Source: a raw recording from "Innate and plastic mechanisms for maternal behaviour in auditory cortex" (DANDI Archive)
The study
Isolated mouse pups emit ultrasonic distress calls made of repeated syllables. Virgin females can learn to retrieve pups while co-housed with a mother and litter. The authors imaged auditory cortex neurons in female mice during sounds, asking how much call sensitivity is innate and how experience with pups and oxytocin shape it.

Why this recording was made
It is one of many, from different mice and stages, and was not chosen for what it shows. This pup-naive virgin female (C57BL/6) was imaged in vivo at baseline, before co-housing. Two-photon imaging of a calcium indicator (type not stated) in excitatory neurons; a cell brightens as calcium rises with firing. The session name lists calls j1a and j3a (non-prototypical) and j8a (prototypical, with the most common interval between syllables). Sound times are not stored, so brightening cannot be matched to a call. One grey panel, 230 frames, 0 to 58.62 s, about 3.9 frames per second, from raw frames 461-694 of 1220. A 5-frame (1.3 s) running mean and slight smoothing blur fast events; fine flicker is photon noise. Contrast is fixed; motion and bleaching are uncorrected. Scale unknown; the picture may be rotated or mirrored.

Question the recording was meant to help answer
How do excitatory neurons in a pup-naive female's auditory cortex respond to prototypical and non-prototypical pup calls?

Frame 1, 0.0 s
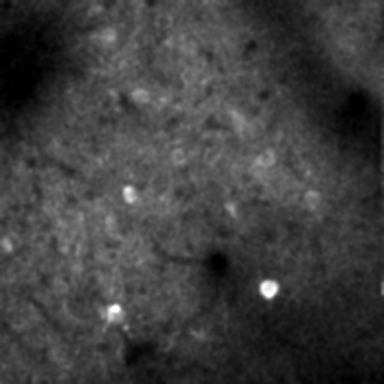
This is a patch of auditory cortex in an awake or anaesthetised (not stated) pup-naive female, probably in the superficial layers. Its excitatory neurons carry a calcium indicator: spikes open voltage-gated calcium channels, calcium enters the cell, and the soma brightens, then fades over a second or so as pumps clear it. These neurons receive sound-driven input from thalamus and neighbouring cortex, while local inhibition, known from other work, keeps their firing sparse. The recording asks which of them respond to pup calls with typical or altered syllable timing before the female has any experience of pups.

At this moment most excitatory neurons appear to be at low calcium. Several somata show only as faint rings, as expected when indicator fills the cytoplasm but not the nucleus, within a diffuse glow from the neuropil, the mesh of dendrites and axons. Blood vessels lack indicator and absorb light, which probably explains the broad dark bands and the compact dark spot with a thin branch. A few somata are far brighter, one with a short process emerging from it. They could be firing, or could simply hold more indicator or have chronically high calcium, as overfilled cells often do; one frame cannot separate these. Whether they fade will help decide.

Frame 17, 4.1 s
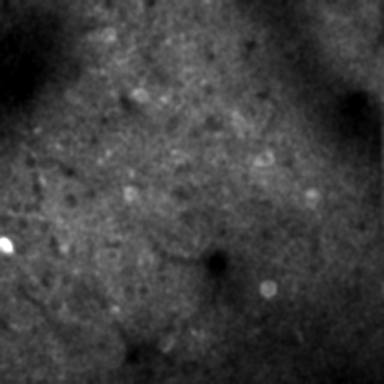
The bright neurons were mostly in the falling phase of calcium transients, which weakens the overfilled-cell explanation: a chronically loaded soma should not dim this much within 4 s. The round neuron near the dark vessel spot falls fastest early and ends as a dim disc. The neuron with a process stays bright to about 1.3 s, then drops to a small speck, and the third fades more gradually. Their staggered declines suggest that each cell stopped firing at its own time, while pumps and exchangers cleared calcium. The decay outlasts the second or so I gave earlier, perhaps because of trailing spikes or a slow indicator.

Meanwhile a neuron at the left edge, modestly bright before, climbs steeply between 3.3 and 4.1 s, probably from a burst of spikes. The neuropil does not brighten with it, so activity is sparse rather than network-wide; whether a call drove it is unknown. Fine texture also shifts by 4.1 s, so slight focus movement may contribute to the smaller changes.

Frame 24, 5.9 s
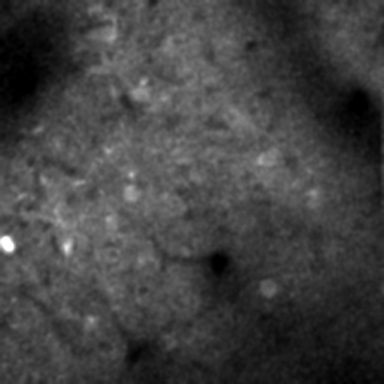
The cortical network probably begins a shared burst of activity near the end of this interval. The neuropil is flat until about 4.6 s, then climbs through 5.1 s to roughly 10% above its quiet level by 5.9 s, over nearly the whole field. The rise starts before most of the sideways drift, and it is almost all gain, where a focus change should swap brighter texture for dimmer. Neuropil calcium pools axons and dendrites of many neurons in other cortex (PMC5519560), so this would be a population response, though its trigger is unknown.

A small cell or process right of the left-edge neuron brightens with it, steadily from 5.1 to 5.9 s, so spiking now looks at least as likely as movement into focus. The left-edge neuron rose earlier and keeps its calcium high for nearly 2 s, suggesting continued firing or slow clearance; it is too bright on this display to show a peak. The round neuron near the vessel spot dims slightly further, the tail of its transient, so not every cell joins in.

The brain also moves from about 5.1 s: a ring-shaped soma right of centre loses its dark nucleus, and processes appear near the upper-left vessel. Refocusing may therefore add to the smaller changes.

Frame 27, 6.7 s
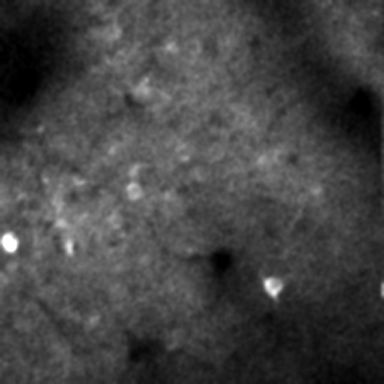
The network burst peaks here: the neuropil reaches roughly 14% above its quiet level at 6.4 to 6.7 s, counted above the display's black level. Many neurons and their processes are probably active together, although the brain moves sideways at the same time and may share the same cause, such as a body movement.

At this peak the round neuron near the vessel spot probably enters a new calcium transient. It stays dim to 6.1 s, then brightens at 6.4 s and further at 6.7 s, as the even disc becomes an angular soma with a brighter rim and short processes. The imaging plane has therefore moved to another part of the cell, and better-focused, indicator-rich cytoplasm could add to the gain. This makes my earlier reading of its dimming as pure calcium decay less secure.

The small cell beside the left-edge neuron is brightest at about 6.1 s and then narrows, so firing and refocusing are hard to separate there. The left-edge neuron remains saturated. Another structure brightens at the right edge over the same frames as the angular soma, but too little of it is visible to identify it.

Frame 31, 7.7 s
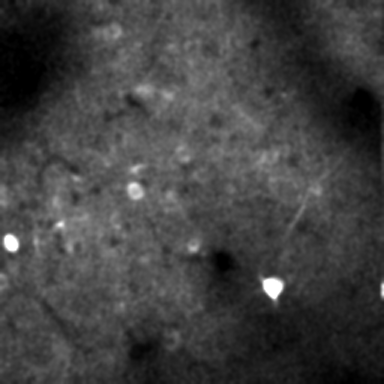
The shared burst is subsiding while the angular neuron near the vessel spot is probably still accumulating calcium. The neuropil falls from roughly 14% to 9% above its quiet level, but this soma brightens until it saturates by about 7.2 s and stays there to 7.7 s. Its angular outline and short processes hardly change meanwhile, so spiking is now a better explanation than refocusing alone, although saturation hides any peak. The structure at the right edge rises over the same second, so it may share the drive or the change of plane.

The ring-shaped soma left of centre also brightens, mostly by 7.2 s, and keeps its darker nucleus. A small soma beside the vessel branch emerges between 7.2 and 7.7 s. Either could be firing, but the plane is still moving: a thin, straight process, probably a dendrite, sharpens above the angular neuron, and thin dark vessel-like lines come into view near the left side. The process cannot be traced to a soma.

The small cell beside the left-edge neuron fades along with the neuropil, which fits the end of a shared burst as well as a focus change. The left-edge neuron remains saturated.

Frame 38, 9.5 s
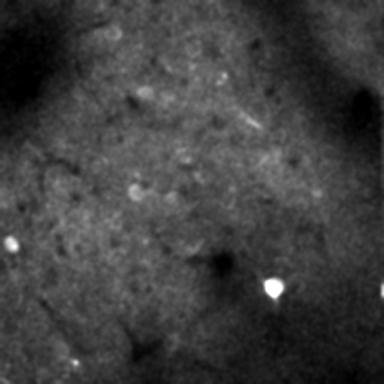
The network stays mildly active before it quietens. The neuropil holds at roughly 9% above its quiet level until about 9.0 s, perhaps a weaker second wave, then drops to about 5% by 9.5 s.

The left-edge neuron is probably now clearing calcium after about 4 s at saturation. Its soma keeps its oval outline but shrinks slightly, drops below saturation around 9.0 s and looks uneven by 9.5 s. With few or no new spikes, pumps and exchangers would produce such a decline. The ring-shaped soma left of centre dims mainly before 8.7 s. The small soma beside the vessel branch is brightest near 8.0 s, then fades smoothly and thins to a crescent.

Movement continues, so refocusing cannot be excluded for the last two: the dendrite-like process above the angular neuron fades while another, nearer the upper-right vessel, sharpens by about 9.0 s, and the ring opens on one side. A smooth rise and fall over a few seconds nevertheless still fits a brief burst in the vessel-side soma.

The angular neuron stays saturated, so it still holds high calcium after the network wave fades, and the structure at the right edge stays bright too. Whether the angular neuron is still spiking is hidden.

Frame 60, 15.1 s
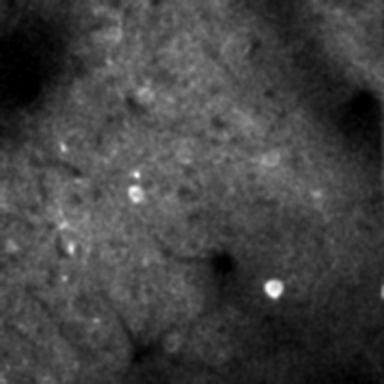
A second network burst begins near the end of this interval after several quiet seconds. The neuropil sits at its resting level from about 10.2 to 14.3 s, then climbs to roughly 12% above it by 15.1 s, most strongly toward the left and the upper vessel. The framing has hardly moved sideways, and gains far outnumber losses, so calcium entry into many neurites is a better explanation than refocusing alone.

The ring-shaped soma left of centre probably fires a burst as this begins. It dims slowly to 14.1 s, rises from about 14.6 s and by 15.1 s stands nearly three times as far above its surroundings, still with its darker nucleus. A small spot just above it lights up too, perhaps its dendrite in cross-section carrying calcium from back-propagating spikes. Puncta and short processes farther left, including the small cell beside the left-edge neuron, brighten in the same second. No call can be assigned to this activity.

Before that, the left-edge neuron clears most of its calcium by 11.3 s, rebounds weakly around 12.3 s, from a few spikes or slight movement, then fades to a faint disc. The angular neuron falls just below saturation and shows a dimmer centre, so it too is probably clearing calcium, very slowly.

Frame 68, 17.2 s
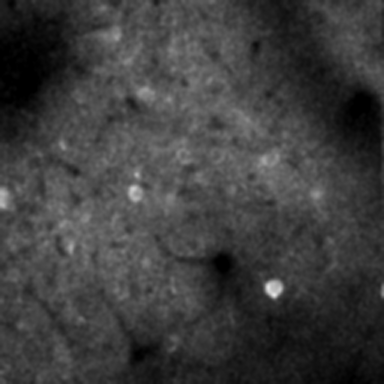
The network burst peaks between about 15.4 and 15.9 s, with the neuropil roughly 14% above its quiet level, and is nearly over by 17.2 s. Cells follow it with their own delays. The ring-shaped soma left of centre is brightest around 15.6 s and down to a moderately bright ring by 17.2 s.

A second left-edge neuron, above the one active earlier and cut by the edge of the field, probably fires a burst: it climbs from almost nothing at 15.1 s to bright by 16.1 to 16.4 s, then dims. The earlier, lower neuron remains a faint disc with only a slight rise. Staggered peaks within a shared wave suggest that common input recruits neurons by different amounts and at different times.

The spot above the ring-shaped soma, the puncta and small cell farther left, and a branched process there, probably a dendrite, are brightest from 15.4 to 16.4 s and fade by about 17 s, much as the neuropil does. Thin dendrites can clear calcium faster than somata. Some movement is mixed in, since a nearby thin vessel changes shape, and the spot's later peak weakens the back-propagation reading. The angular neuron dims only slightly and does not join in.

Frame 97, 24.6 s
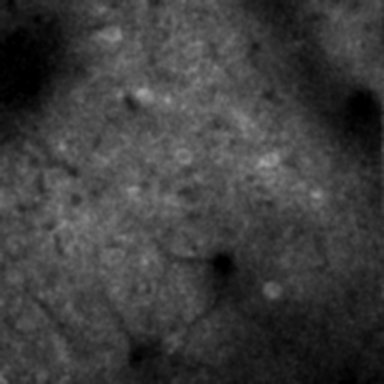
The three most active neurons are probably returning toward resting calcium, with no clear new burst among them. The upper left-edge neuron clears first and is near background by about 20 s, while the lower one stays dim throughout. The ring-shaped soma left of centre fades steadily from 17.2 s to a faint patch at 24.6 s. The angular neuron stays bright until about 18.4 s, falls fastest between 19.7 and 22.0 s, then lingers as a dim, round disc.

That faster fall suggests its earlier slow dimming was not simply slow clearance, as I proposed: continued spiking probably held calcium up until about 18 to 19 s, although a saturated indicator could also produce such a plateau. The structure at the right edge dims over the same seconds. Loss of the angular outline leaves room for some refocusing. However, the vessel branch stays in place and the faint rings near the centre and right of centre keep similar brightness, so movement or bleaching alone is unlikely to explain the declines.

The neuropil returns to its resting level and makes only a slight rise, about 3%, near 21 s. The population looks quiet between bursts, whether or not calls were playing.

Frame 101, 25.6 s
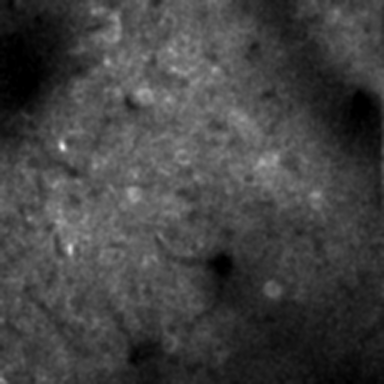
Another network burst is starting. Over this second the neuropil rises from its quiet level to roughly 10% above it, most strongly toward the upper left, with almost no sideways movement. No soma shows a convincing large transient yet, so the first visible sign is calcium in the mesh of axons and dendrites and in a few small structures.

Two of those, toward the left, brighten strongly, the upper from about 25.1 s and the lower by 25.3 s. The lower is the small cell or process that brightened near 6 and 15 s, and the upper is a punctum that also lit near 15 s. Their return with the neuropil makes recurrent activity more likely than chance movement into focus. The ring-shaped soma left of centre reappears only as a modest disc.

The imaged plane is probably shifting as well: a soma beside the small dark vessel gap near the upper-left vessel turns from a filled patch into a ring, another above it becomes hook-shaped, and the oblique vessel below the vessel spot fades while its upper branch sharpens. Movement and activity may therefore coincide, and refocusing can explain part of the gain. The formerly angular neuron stays dim.

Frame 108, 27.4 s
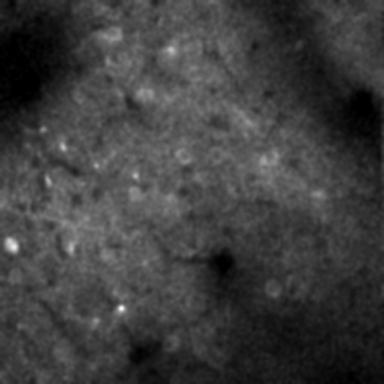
The network burst peaks near 26.1 s, with the neuropil roughly 15% above its quiet level, and is largely over by 27.4 s. The lower left-edge neuron probably fires as it wanes: its soma is barely visible at 26.1 s, bright by 26.6 s and brightest around 27.1 s, with little decay by 27.4 s. It far outshines its neighbours, so calcium entry is likelier than refocusing alone. Its upper neighbour, which fired near 16 s, stays dim, so similar waves recruit different cells.

Smaller structures peak in sequence. The small cell and the upper punctum farther left are brightest by about 26.4 s, then fade. The spot above the ring-shaped soma peaks near 26.6 to 26.9 s while that soma dims, further weakening the back-propagation reading. Toward the bottom left, a short, angled process peaks around 26.6 s, and a neighbouring punctum, lying where the process-bearing neuron was at 0 s, keeps brightening to 27.4 s; it may be part of that cell.

The plane is moving too: the formerly angular neuron turns from an even disc into a faint ring as its nucleus enters the slice. Sliding through focus could add to the sequence, but would not readily produce the field-wide gain.

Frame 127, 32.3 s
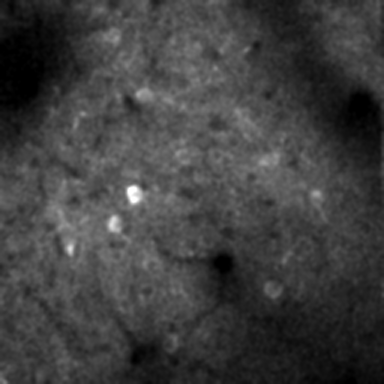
Two neighbouring excitatory neurons left of centre probably fire almost together at the end of this interval, the closest to coincident firing so far. The ring-shaped soma stays dim through 31.5 s, then saturates by 32.3 s. The soma just below it is already emerging at 31.5 s and brightens strongly by 32.3 s. Their onsets differ by less than the running mean can reliably order. The neuropil begins to rise with them, to about 5% above its quiet level at 32.3 s, which favours shared input, a call or spontaneous cortical activity, although chance is not excluded.

The small cell beside the left-edge neurons brightens too, as it has in each earlier burst. The plane is shifting again, since the formerly angular neuron's ring sharpens and fine processes appear near the upper-left vessel, but refocusing alone is unlikely to account for the ring-shaped soma's very large gain.

Before this, the network is quiet: the neuropil stays near its resting level from about 28 to 31.5 s, the lower left-edge neuron clears most of its calcium by 29.7 s and does not join in, and the bottom-left punctum fades over the same period.

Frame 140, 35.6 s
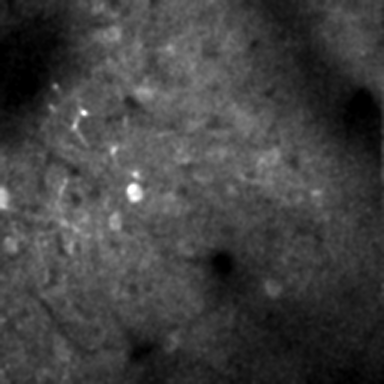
The two neighbouring neurons left of centre diverge after their joint onset: the ring-shaped soma saturates to about 33.3 s and still holds high calcium at 35.6 s, whereas the one below it is much dimmer by 33.8 s. The upper neuron probably fired more spikes or for longer, so any shared input did not drive them equally. The small cell beside the left-edge pair brightens to about 33.3 s and the formerly angular neuron makes a modest rise, so several cells take part. The neuropil peaks at roughly 8% above its quiet level near 32.8 s. This wave is strongest left of centre and largely spares the top of the field, unlike the broader earlier ones.

By 35.6 s another wave is beginning: the neuropil climbs again to about 7%. The upper left-edge neuron, last active near 16 s, brightens, the lower one starts to rise more faintly, and a branched process near the upper-left vessel lengthens. The spot above the ring-shaped soma returns about 3 s after that soma's burst, arguing against back-propagation. This spot has now lit with the network near 16, 26 and 35 s. Repeated sound, a recurring internal state or recurring body movement could explain that.

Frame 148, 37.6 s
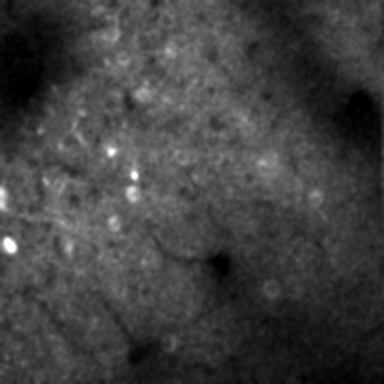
A network burst peaks near 36.3 s, with the neuropil roughly 10% above its quiet level, and the two left-edge neurons rise in overlapping sequence. The upper one saturates by about 36.3 s and begins to dim by 37.4 s. The lower one, already moderately bright at 36.3 s, climbs more slowly and saturates by 37.4 s with little change of outline, so its main burst runs about a second later. Shared input with different delays would fit. Fine processes beside the upper neuron, perhaps its dendrites, show most clearly near 36.6 s.

The spot above the ring-shaped soma and a punctum beyond it brighten with this burst, mostly before the clearest focus shift, and the soma below the ring-shaped one rises again to about 36.6 s. The broad waves near 6.5, 15.6, 26 and 36 s are 9 to 10.5 s apart. A repeated stimulus could pace them, but so could an internal rhythm or body movement, and four events are few.

The ring-shaped soma loses calcium after 36.6 s, reappearing as a ring. From about 36.9 s the vessel branch sharpens, the formerly angular neuron's nucleus darkens and the branched process fades, so refocusing contributes to the late changes.

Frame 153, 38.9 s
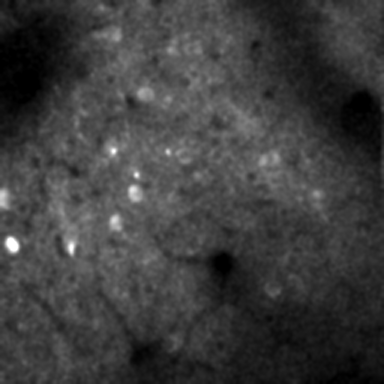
The upper left-edge neuron has already lost its peak calcium and then pauses: it is below saturation by 37.6 s and stays moderately bright from 37.9 to 38.9 s, as if a few further spikes were offsetting clearance. The lower one is saturated throughout, hiding whether it is still firing. The network wave subsides meanwhile, with the neuropil falling from roughly 6% to 2% above its quiet level.

The cortex is also changing depth again. The vessel branch fades, the formerly angular neuron's ring becomes a crescent, paired ring-like profiles emerge near the top, and a new punctum appears near the centre by 38.7 to 38.9 s. The spot above the ring-shaped soma and the punctum beyond it shrink, so calcium clearance and refocusing are mixed there.

The small cell beside the left-edge pair brightens from about 38.1 s into a narrow, tapered profile, and the soma below the ring-shaped one gains a little over the same frames. These two also rose together near 33 s, so renewed spiking from shared input is possible, but the small cell's changed outline makes refocusing hard to exclude. The ring-shaped soma looks more filled without a clear burst.

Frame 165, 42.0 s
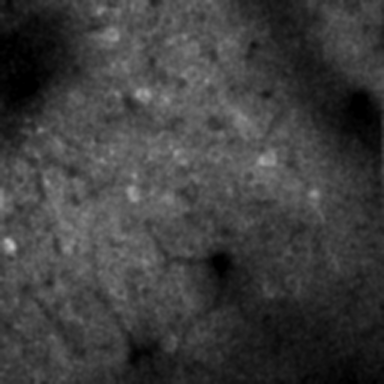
Several active excitatory neurons are probably returning toward resting calcium, with no clear new somatic burst. Left of centre, the soma below the ring-shaped soma fades steadily with little change of outline and is almost lost by about 41.0 s. The ring-shaped soma dims more slowly and remains a modest disc.

The lower left-edge neuron stays saturated until about 40.4 s, then falls quickly and is moderately bright and uneven by 42.0 s. As in earlier transients, an end to spiking followed by calcium extrusion fits this. Its upper neighbour keeps fading, but a slight sideways drift now carries it farther out of the field, exaggerating its loss.

The punctum near the centre peaks around 39.4 to 39.9 s and is nearly gone by 41.0 s, perhaps from brief calcium entry into a dendrite or passage through focus. The small cell beside the left-edge pair fades too. The formerly angular neuron's crescent also weakens and the ring right of centre fills in, so changing depth contributes. The neuropil makes only a small, broad rise, about 5% near 40.5 s, which no bright soma follows.

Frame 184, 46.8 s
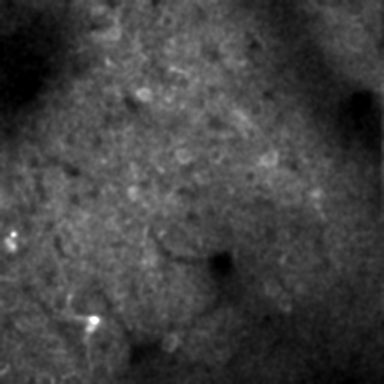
Two neurons probably fire while the network is quiet, and a new network burst then follows. The ring-shaped soma left of centre brightens from 42.7 s, peaks around 43.5 to 44.5 s with little change of outline, then clears calcium. A small soma beside the vessel branch follows: its triangular body and an adjoining punctum are brightest near 44.5 s and nearly faded by 46.8 s. The neuropil stays within about 1% of its quiet level until 45.1 s, so these two need no network-wide drive.

From 45.3 s the neuropil climbs, reaching roughly 9% by 46.8 s. A neuron at the bottom left, where a short, angled process lit near 26.6 s, appears by 45.3 s and saturates by 46.1 s, with thin processes, probably dendrites, filled with calcium. The lower left-edge neuron, dim since about 43.5 s, rises over the same period. A punctum touching it keeps brightening to 46.8 s after the soma has levelled off, so it may be a separate process.

Shared input fits this joint activity better than chance, and the wave comes about 10 s after the last broad one. Rings near the centre and top also sharpen from about 45.3 s, so a depth shift is mixed in, though refocusing alone would hardly explain the bottom-left cell's saturation.

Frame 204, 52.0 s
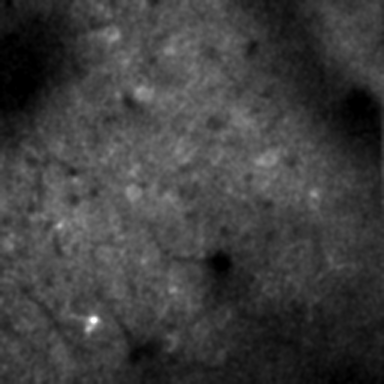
The bottom-left neuron probably still holds a high calcium load about 6 s after its rise. Its soma remains saturated and is only slightly smaller by 52.0 s, so whether it is still firing is hidden. Its fine processes fade or reappear at different times, which fits shifting depth, though thin dendrites may also clear calcium sooner.

The network burst does not end at once. The neuropil dips to about 5% above its quiet level near 48 s, rises again to about 8% at 48.9 s and has a last weak swell near 51.3 s. The lower left-edge neuron follows the first two: it dims by 47.6 s, rebounds through 48.6 to 49.4 s, then drops sharply by 50.2 s and is near background by 52.0 s. Its rebound with the neuropil makes a few more spikes a likelier reading. The punctum touching it follows broadly the same course, so my suggestion of a separate process is weaker; it could be this neuron's dendrite, or move through focus with it.

A ring-shaped soma appears near the top as the pair drops, so refocusing may exaggerate that loss. By 52.0 s the vessel branch shortens, top rings blur, the ring-shaped soma left of centre becomes an even disc, and new puncta emerge, so the plane is moving again.

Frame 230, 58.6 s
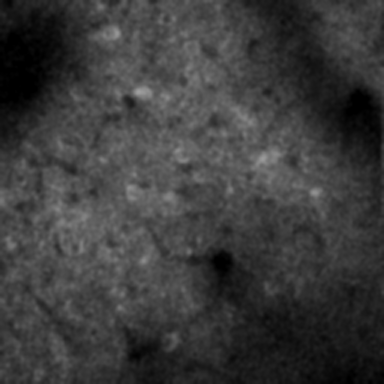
The bottom-left neuron probably stops firing and clears its calcium: its saturated soma dims through 53.0 s, is faint by 54.3 s and only a trace by 55.3 s. As it fades, the triangular neuron beside the vessel branch probably fires a burst. It is inconspicuous at 54.3 s, very bright with its adjoining punctum by 55.3 s, much dimmer by 56.3 s and nearly gone by 58.6 s. A thin process from its tip, probably a dendrite, shows only at the peak. The same triangle and punctum lit up near 44.5 s, so this looks like a repeat transient in one cell, each time while the neuropil was quiet.

A weak network wave may follow: the neuropil rises only about 4% near 56.7 s. The lower left-edge neuron brightens modestly around 56.3 to 57.6 s, and puncta farther right and toward the upper-left vessel come and go with it. A few spikes would explain this, but the vessel branch lengthens meanwhile, so refocusing may contribute.

The recording ends with most neurons dim and the neuropil at rest. Somatic activity was sparse and often staggered, on top of recurring broad waves; without sound times, it cannot show whether this naive cortex distinguished the calls.

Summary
Excitatory neurons in this naive auditory cortex show two kinds of activity. Individual cells have large, sparse calcium transients that clear over seconds. The whole network also brightens in brief waves: the neuropil, pooled axons and dendrites, rises roughly 9 to 15% near 6.5, 15.6, 26, 36 and 47 s, with smaller rises near 33 and 49 s. Gains far outnumber losses in these waves, so calcium entry is likelier than focus change alone, although brain movement often accompanies them.

At 0 s three neurons already hold high calcium and soon dim. A lower left-edge neuron loads from 3.3 s, before the first wave, and clears by 11.3 s. The neuron near the vessel spot stays high from about 7 to 18 s, then falls to a dim disc. The ring-shaped soma is active near 15, 32 and 44 s, joined at 32 s by the soma below it. Of the two left-edge cells, the upper fires near 16 and 36 s, the lower near 27, 37 and 46 s. A bottom-left neuron loads from 45 s; the triangular neuron fires near 44.5 and 55 s, when the neuropil is quiet. Most are dim at 58.6 s.

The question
The movie does not answer it. It shows that the naive cortex can be broadly active, and that different cells join different waves. The larger waves come 9 to 10.5 s apart. Regular sound presentation could pace them, but the regularity rests on few events and another baseline recording from this mouse shows no such spacing. Sounds and small body movements are also hard to separate in mice, because sounds can evoke movements (PMC9905016). Sound times are missing, so no wave or transient can be called evoked, and j8a cannot be compared with j1a or j3a. The quiet seconds near 11 to 14, 22 to 24 and 58 s show that the waves subside, not what ended them.

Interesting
1. The neuropil waves recur about every 10 s, and those near 16, 26 and 36 s share a spatial pattern. They could be call responses, spontaneous network events or arousal and movement. I am fairly sure of the waves, unsure of their regularity and cause. Sound, pupil and movement timestamps with a calcium-insensitive marker would separate these.

2. The neuron near the vessel spot holds high calcium for about 11 s, then falls faster, and a structure at the right edge rises and fades with it. This could mean sustained firing, indicator saturation, an unhealthy cell or shared focus change. I am fairly sure of the plateau, unsure of its cause. Cell-attached recording during imaging would help.

3. Two neighbours left of centre start nearly together by 32.3 s as the neuropil rises, but one stays high much longer. Shared input with unequal drive or intrinsic excitability could explain this. I am moderately sure of the divergence. Repeated trials, with and without sound, would show whether the pairing recurs.

